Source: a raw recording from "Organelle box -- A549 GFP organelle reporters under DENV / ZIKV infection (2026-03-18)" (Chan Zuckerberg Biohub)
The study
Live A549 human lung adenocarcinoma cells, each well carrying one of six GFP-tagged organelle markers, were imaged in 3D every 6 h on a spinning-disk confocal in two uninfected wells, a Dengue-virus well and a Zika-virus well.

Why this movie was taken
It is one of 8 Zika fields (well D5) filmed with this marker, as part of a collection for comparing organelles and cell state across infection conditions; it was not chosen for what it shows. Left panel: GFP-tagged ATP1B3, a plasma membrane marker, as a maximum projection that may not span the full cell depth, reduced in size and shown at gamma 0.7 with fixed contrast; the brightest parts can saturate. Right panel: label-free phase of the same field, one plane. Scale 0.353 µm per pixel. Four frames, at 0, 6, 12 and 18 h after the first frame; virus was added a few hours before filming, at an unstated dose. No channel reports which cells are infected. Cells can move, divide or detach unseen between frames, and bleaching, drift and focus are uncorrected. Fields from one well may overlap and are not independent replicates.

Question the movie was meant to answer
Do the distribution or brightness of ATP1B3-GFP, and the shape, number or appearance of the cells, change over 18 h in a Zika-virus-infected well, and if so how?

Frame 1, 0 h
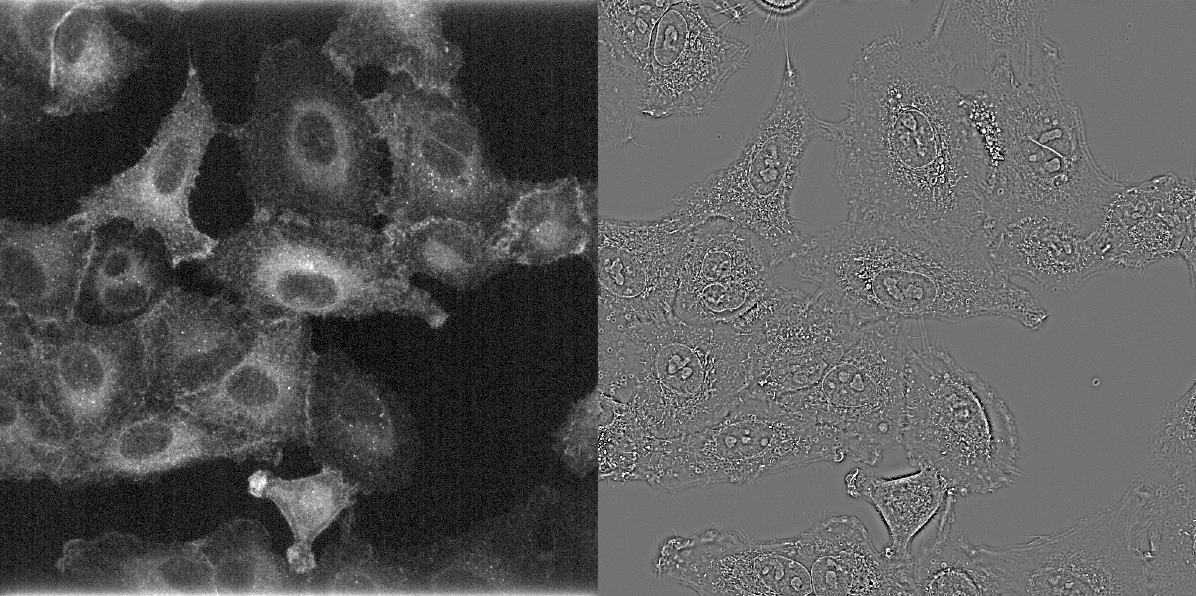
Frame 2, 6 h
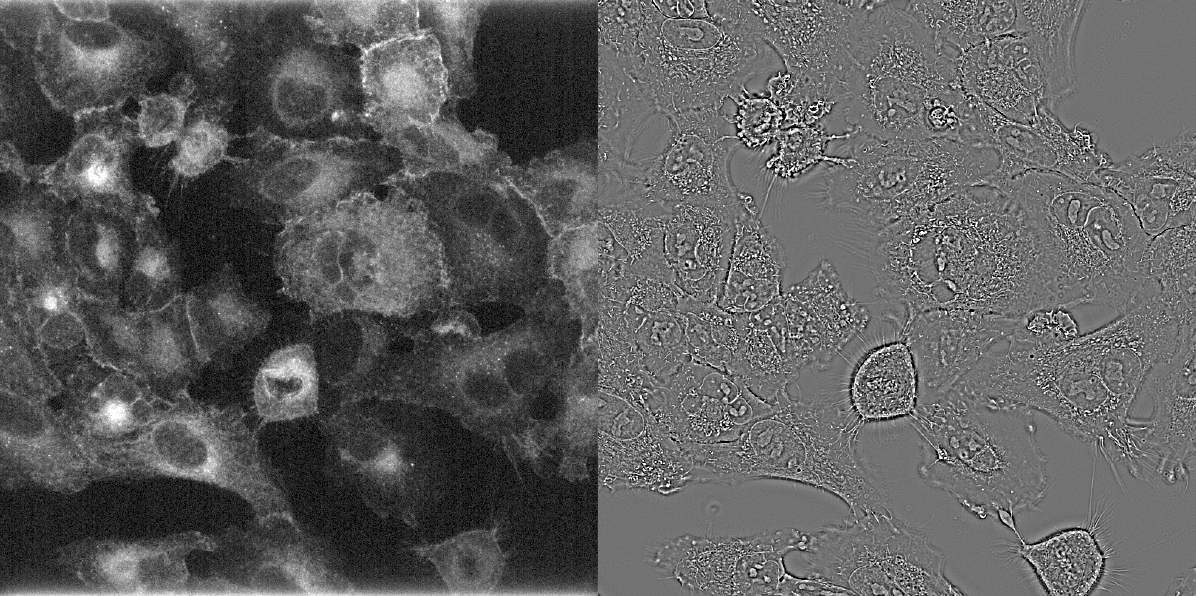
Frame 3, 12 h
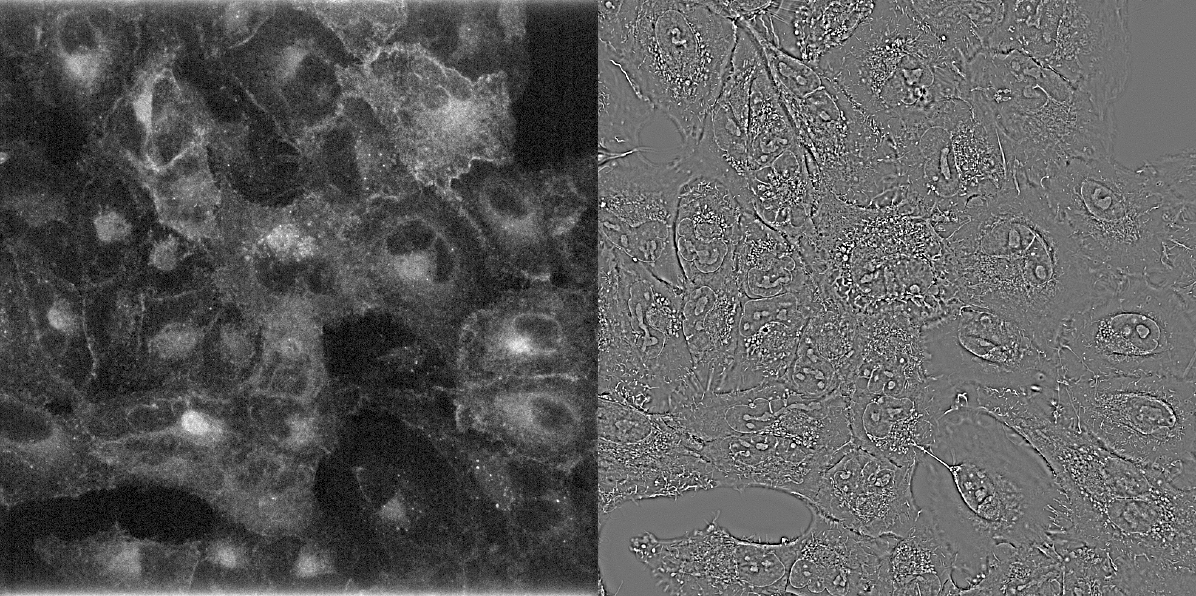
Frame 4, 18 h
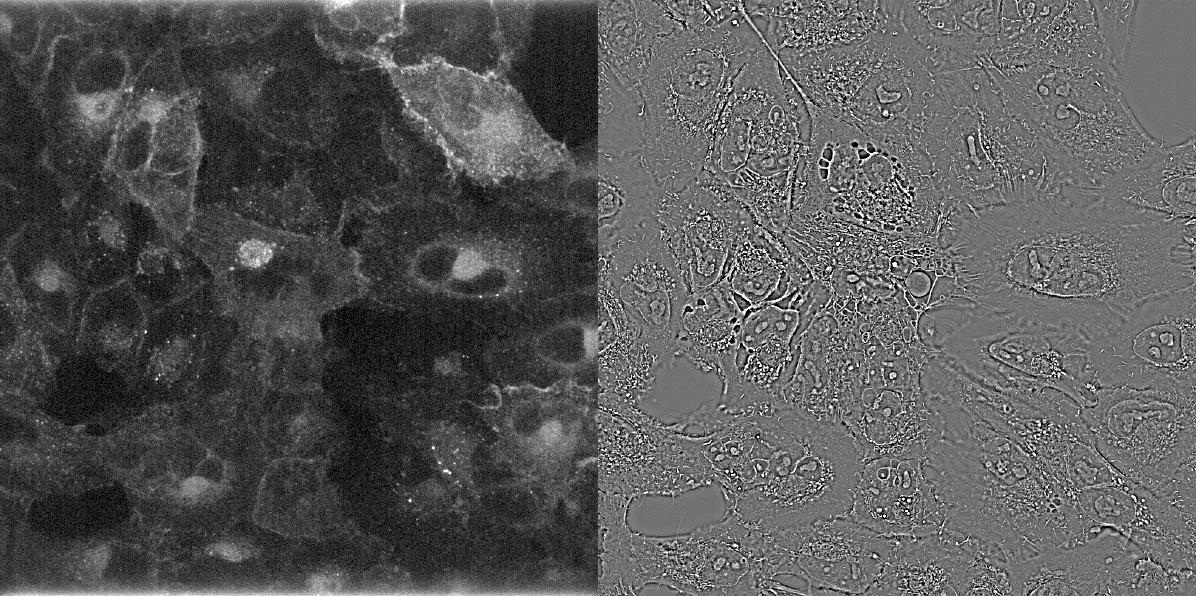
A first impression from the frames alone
ATP1B3 gathers into compact juxtanuclear patches, with the nucleus curved around many of them. Seen: at 0 h most cells hold a broad perinuclear haze. From 6 h several cells have a compact patch beside the nucleus, and by 12 h patches are widespread, many over granular cytoplasm in phase with the nucleus bent around them. The notes record broad haze in the uninfected cells examined at 12 h. Known: β subunits assemble with α in the ER before export, and Zika gathers ER into perinuclear replication clusters. Inference: the patch could be pump subunit held in virus-gathered ER, making ATP1B3 an accidental live reporter of the replication site. Compacted Golgi, recycling endosomes or stress could look the same.

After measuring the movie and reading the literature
Membrane pump marker condenses beside nuclei in Zika well
In two fields of a Zika-infected well, and less clearly in one field of a Dengue-infected well, a tagged sodium-pump subunit in lung cells shrinks from a broad haze to a tight patch beside the nucleus (19 of 29 high-contrast spots in Zika, 3 of 12 in Dengue, 0 of 38 in uninfected fields); whether the patch is the virus's replication site was not tested.

The cause could not be tested: there is no viral, ER or Golgi label, one well per virus, and no infection status per cell. What follows separates what is seen from that.

Seen: in the Zika well, ATP1B3-GFP, a tagged sodium-pump subunit, forms tight patches beside nuclei. In the main movie they are few at 0 h, present at 6 h and widespread later. A second field of the same well agrees; a Dengue field shows some; three uninfected fields from two wells keep broad haze. Among high-contrast crops at 12-18 h, 19 of 29 in Zika, 3 of 12 in Dengue and 0 of 38 in uninfected fields were strictly compact. Crops were selected peaks and scoring was imperfectly blind. A detector gave 11, 14 and 15 hits at 18 h in infected fields and 1, 1 and 2 in controls. Its cutoff was chosen after a sweep; the loosest gave 20-22 against 6-10.

Patches do not brighten; the surround fades while control medians do not fall. This is contraction plus loss of haze rather than accumulation.

Several results weaken the story. Infected fields already lead at 0 h (3-5 hits against 0-2). Dengue rises by detector but not by strict crops (2/5, then 1/7). Only about 3 of 23 patches look ring-like. Phase texture under patches differs from controls in one measure and not in another. Some uninfected nuclei bend too.

Artefacts: dimming, noise and threshold changes do not create the difference, crowding does not explain it, and edge bands were excluded. The maximum projection could exaggerate a patch by stacking a thick cell centre, or fill a ring, and may miss depth; it was the same in controls, but a change in cell height with infection cannot be excluded. Phase is one plane. Gamma was undone; four frames miss what happens between.

Inferred: the best candidate is the known Zika compartment of condensed ER beside a bean-shaped nucleus (PMC8699624; PMC10754076), at about 0.65. Published compartments are mostly toroidal, and most of these are not. Golgi or recycling endosomes at the centrosome are the main rival; published Golgi disperses or expands, but it also attaches to the compartment.

What is left as new is narrow: a surface-pump marker, not an ER marker, shows such a patch live in A549 cells. I found no report of this. Staining for dsRNA, calnexin and GM130 in replicate wells would decide it.

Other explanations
1. Golgi or pericentriolar recycling compartment, compacted or unmasked as haze fades: about 0.35 as main location. For: single juxtanuclear site; core signal does not rise; mostly filled, not ring-like. Against: Golgi is reported more dispersed or expanded in Zika/Dengue cells (PMC13517270; PMC8648732). It can coexist with the viral compartment, since Golgi sits on its surface and core. Untested.
2. General stress, interferon response or dying cells: about 0.12. For: GFP fades and some cells are vacuolated at 18 h. Against: patched cells are mostly flat with intact nuclei, and patches precede most of the fading. Untested.
3. Well-to-well difference unrelated to virus: about 0.1. For: infected fields already differ at 0 h (3-5 against 0-2 hits). Against: two uninfected wells agree. Cannot be excluded.
4. Cell shape seen through projection (a thick centre in a flattened cell): about 0.07; no z data to test it.
5. Crowding: under 0.05; control of similar cover lacks patches.
6. Bleaching, saturation, edge bands, display: under 0.03.

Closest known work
Nearest, PMC8699624 (passages read): Zika, and more slowly Dengue, condense ER into a compact toroidal or spherical viroplasm beside a concave nucleus, with centrosome and Golgi associated. Same: place, compactness, bent nuclei. Differs: SNB19 astrocytoma, fixed, calnexin/envelope stain; mostly toroidal where ours mostly are not. Left as new: only that ATP1B3-GFP shows such a patch live in A549.
PMC10754076 (passages read): live perinuclear ER concentration, 50-300 µm², Zika and Dengue; HeLa, ER marker, from 16 h.
PMC13517270 (passages read): NS3 drives a similar structure; Golgi dispersed on surface or core.
PMC8648732 (passages read): Golgi expansion in Zika/Dengue cells.
PMC10766649 (passages read): SUN2 aids flavivirus replication, A549 included.
PMC7363852 (passages read): Na,K-ATPase inhibitors block Zika; no pump localisation in passages read.
Abstracts only: PMC7708840, PMC11915877, PMC9640912, PMC8192048.
No paper found that shows ATP1B3 or another pump subunit in the flavivirus compartment; the last search was refused for lack of quota.

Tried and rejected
A loose detector (ratio >1.7-1.9, area <130 µm²) separated conditions poorly because it caught cell edges and haze. Thresholds were swept and 2.5/100 µm² chosen afterwards, so it is exploratory. Confluence, dimming, noise and saturation rejected as causes. 'Gathers' as a rising patch signal rejected: core is flat then falls. 'Granular cytoplasm beneath the patch' not settled: checks disagree. A folder 'other2' was in the data area; I had not opened it and had used all five opens, so it was not used. Nuclear curvature and single-cell tracking were not measured.

